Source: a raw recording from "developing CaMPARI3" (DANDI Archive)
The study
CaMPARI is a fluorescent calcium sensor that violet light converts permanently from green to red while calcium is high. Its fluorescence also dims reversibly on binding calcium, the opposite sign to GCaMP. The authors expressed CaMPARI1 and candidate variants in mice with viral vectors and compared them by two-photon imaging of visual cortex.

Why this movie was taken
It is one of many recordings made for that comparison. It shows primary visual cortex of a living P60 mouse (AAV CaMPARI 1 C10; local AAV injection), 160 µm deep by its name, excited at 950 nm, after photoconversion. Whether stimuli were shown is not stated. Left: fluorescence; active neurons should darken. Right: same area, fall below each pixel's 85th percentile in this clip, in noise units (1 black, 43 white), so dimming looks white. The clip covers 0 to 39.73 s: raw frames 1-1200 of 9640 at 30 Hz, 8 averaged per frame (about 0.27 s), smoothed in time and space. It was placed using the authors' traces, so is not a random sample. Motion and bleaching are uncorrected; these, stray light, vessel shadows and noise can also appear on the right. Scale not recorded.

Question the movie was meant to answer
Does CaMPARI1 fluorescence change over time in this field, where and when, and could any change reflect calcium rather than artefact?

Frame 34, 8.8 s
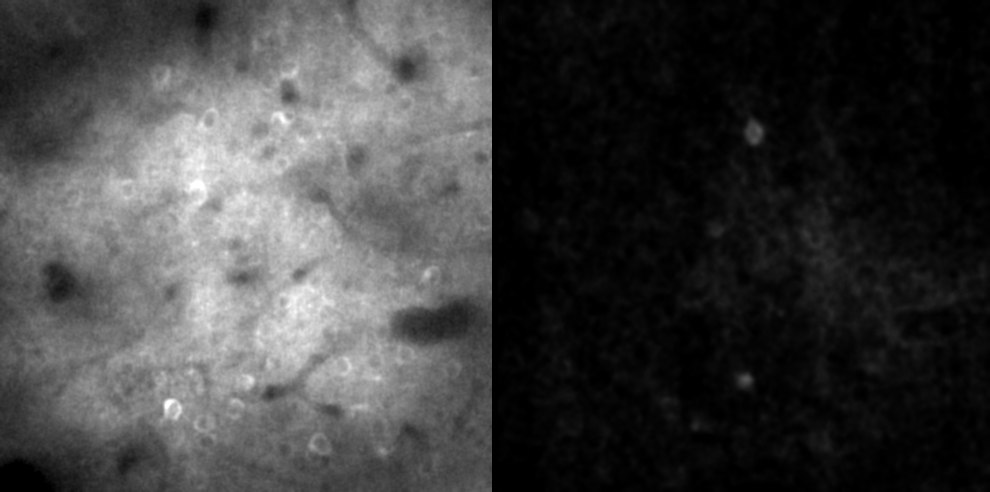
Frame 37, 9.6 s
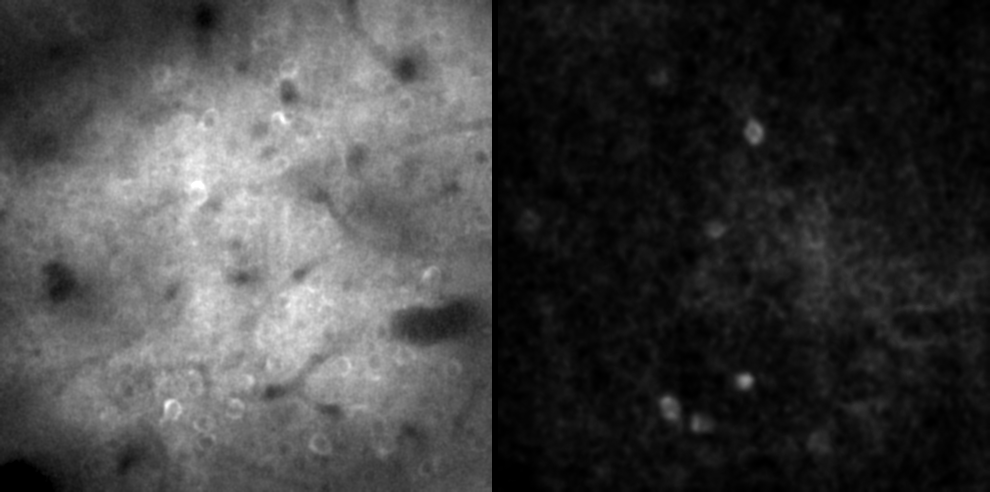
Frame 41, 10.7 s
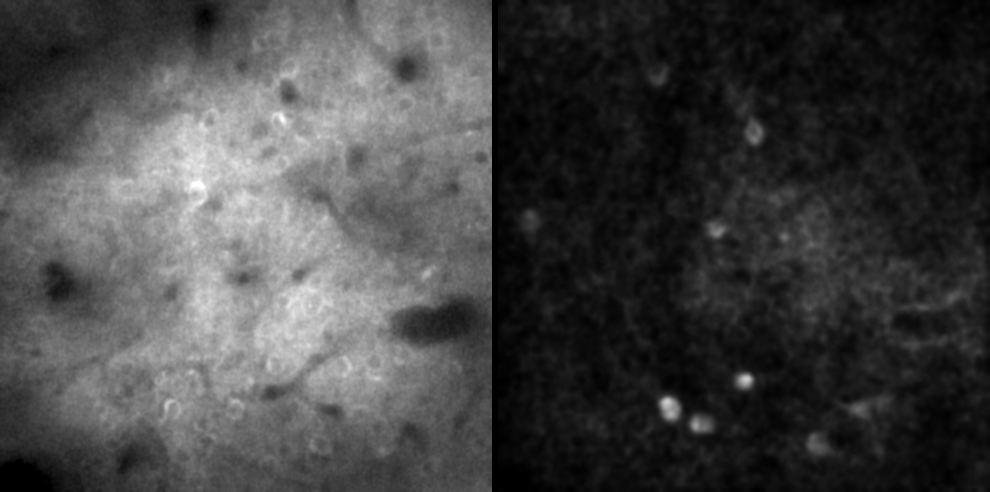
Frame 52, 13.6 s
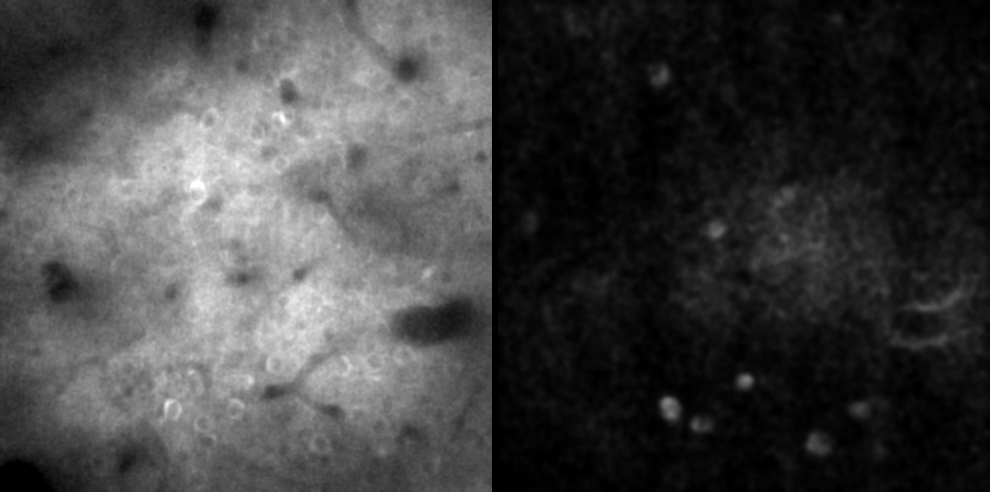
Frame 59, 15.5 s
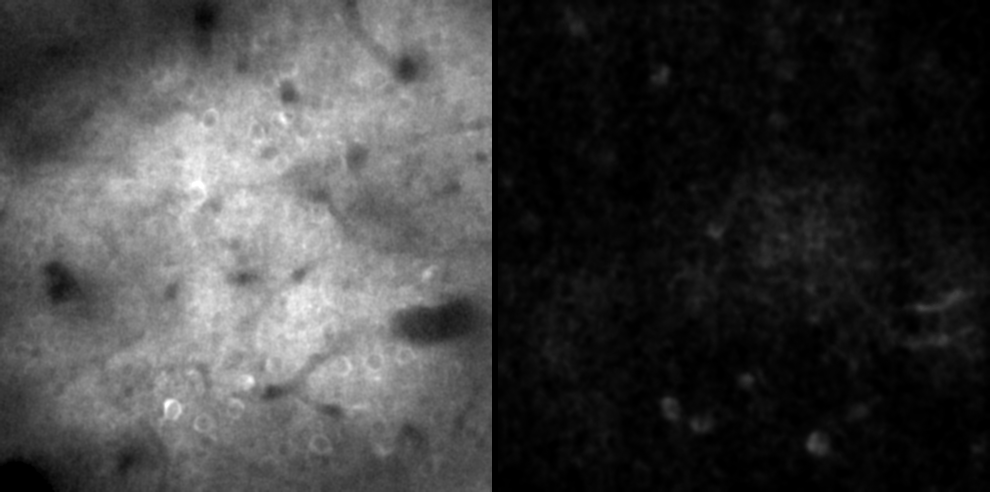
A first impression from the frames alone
The group of dimming neurons shrinks over successive cycles while one neuron's response grows. Seen: the first cycle picks out about eight or nine bodies, including the upper ring, the compact cell, the tapered cell, a cell at the central neuropil's edge and one far from the large vessel. The later cycles are dominated by the bright cluster neuron, whose extra loss grows from about 20% to about 25%, while the compact cell and its neighbour become faint. The neuropil loss is similar each time (12 to 15%). Inference: a shared optical change of nearly constant size should not redistribute among cells like this; adaptation, competition or changing input could.

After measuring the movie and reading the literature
Different neurons dim in each 12-second cycle
In one recording of mouse visual cortex, 8 of 10 detected spots, mostly neurons, changed how much they dimmed across three cycles about 12 s apart, probably because each cycle was a different visual stimulus, while the strongest neuron's response stayed constant rather than growing.

The cause cannot be tested here: there is no stimulus or behaviour log, and only three of about 27 cycles are in the clip. Two parts of the finding fail. The bright neuron does not grow: its loss beyond its ring is 24.1, 25.0 and 22.9% when each cycle has its own baseline, and stays flat within about 2 points over 12 analysis settings. Its growth comes from the excerpt's single baseline plus incomplete recovery, so the display could and did produce it. Steady shrinking is also not shown; there is mainly one step after cycle 1, and two of 11 bodies gain later.

What survives is reshuffling. Nine, seven and six of 11 bodies responded, and 8 of 11 were largest in cycle 1 in all 12 settings. With detection symmetric across cycles and vessel edges removed, 8 of 10 spots changed by over 4 SD (selecting peaks inflates this). One shared gain fails. Averaging and smoothing cannot readily make single somata appear and vanish separately. Movement was at most 0.3 px, and resting structure was stable. The first reader's list favours cycle 1: with three spots found in cycles 2-3, counts are 9-10, 7 and 7-9 of 14. The clip was also chosen for a clear dip.

The cycles share a period of about 12 s and a phase counted from recording start in six of six movies (p=0.003-0.004 at 12 s, 0.018 after scanning). Choosing clips around a dip does not set that phase. It fits a published CaMPARI protocol of 4 s gratings and up to 8 s gray. So I infer, at about 65%, that each cycle is a trial of a different direction. Against this: with one clip per mouse the lock is not significant (p=0.11-0.12, three clips), and 321 s is not a whole number of 12 s trials. A first-trial effect or spontaneous activity remains possible.

Other movies give limited support. Ordered decline appears in at most two of five; changing membership is seen in three but weakly, with negative peaks nearly as common in one. Vessel widening tracks neuropil dimming (r=-0.91), and gratings dim inert GFP, so part of the field-wide dimming is probably blood-related.

The nearest paper I opened, PMC9871923, already reports grating responses and direction-dependent cells with CaMPARI1 in V1. Left as new: one field seen trial by trial, and a hint that stimuli were shown although the file does not say so.

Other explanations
1) First-trial novelty, arousal or adaptation as main cause of the redistribution (about 18%; may add to cycle 1). For: 8 of 11 bodies are largest in cycle 1, the recording's first trial. Against: 2 of 11 gain later; cells share each trial's gain, so three cycles give a 1-in-3 chance that cycle 1 is largest; 3 of 5 other movies show no ordered loss, though none begins at onset. Depressing and sensitizing V1 cells are known.
2) Spontaneous ~0.08 Hz activity or vasomotion with no stimulus (about 12%). For: vessel width follows neuropil dimming (r=-0.91 at 0.5-1 s lag); period varies 11.4-13.3 s; one-clip-per-mouse lock not significant. Against: the six-clip lock.
3) Haemodynamic occlusion or optics: probably adds to field dimming, since gratings dim inert GFP; cannot readily give somata 10-24% more loss than their ring or their separate changes. Under 3% for somata.
4) Motion or depth drift: shifts up to 0.3 px; baseline images correlate 0.95-0.96; the upper ring's resting ratio is 1.02 after it stops responding. Under 2%. Against me: sharpness falls 120 to 102 in dips, expected if bright rings dim.
5) Display: one baseline for the clip explains the bright cell's growth (about 90% for that part only). Beneath it lies incomplete recovery: slow calcium release by CaMPARI1, bleaching or lasting calcium, not separated.

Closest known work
Nearest, PMC9871923 (opened): CaMPARI1 dynamic imaging in mouse V1, 950 nm, 8-direction gratings; fluorescence falls in some cells and a subset (fraction 0.086) differ by direction. Same sensor, area and sign; it reports averages over trials. What is left as new is only a trial-by-trial view of one field and evidence for a stimulus clock in this archive. PMC12119086 (opened): gratings dim inert GFP under two-photon imaging, linked to vessel dilation; matches field dimming, not reshuffling. PMC8873261 (opened): depressing and sensitizing V1 cells, but within a 10 s stimulus and with GCaMP. PMC6202339 (opened): slow calcium unbinding of CaMPARI1. PMC7018721 (not opened; abstract): variable sparse V1 responses across trials.

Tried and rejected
Growth of the bright neuron. Motion and depth drift. Common gain on a fixed set of cells. An 8 s trial period. Ordered shrinkage as a rule across movies. Fixed-window amplitudes in a check understated early-peaking cells, so minimum-in-window values with a matched null were used. Count of 9 of 11 bodies peaking in cycle 1 in my first draft was wrong; it is 8 of 11. Could not run: stimulus-order test, all cycles of the full recording, behaviour comparison.

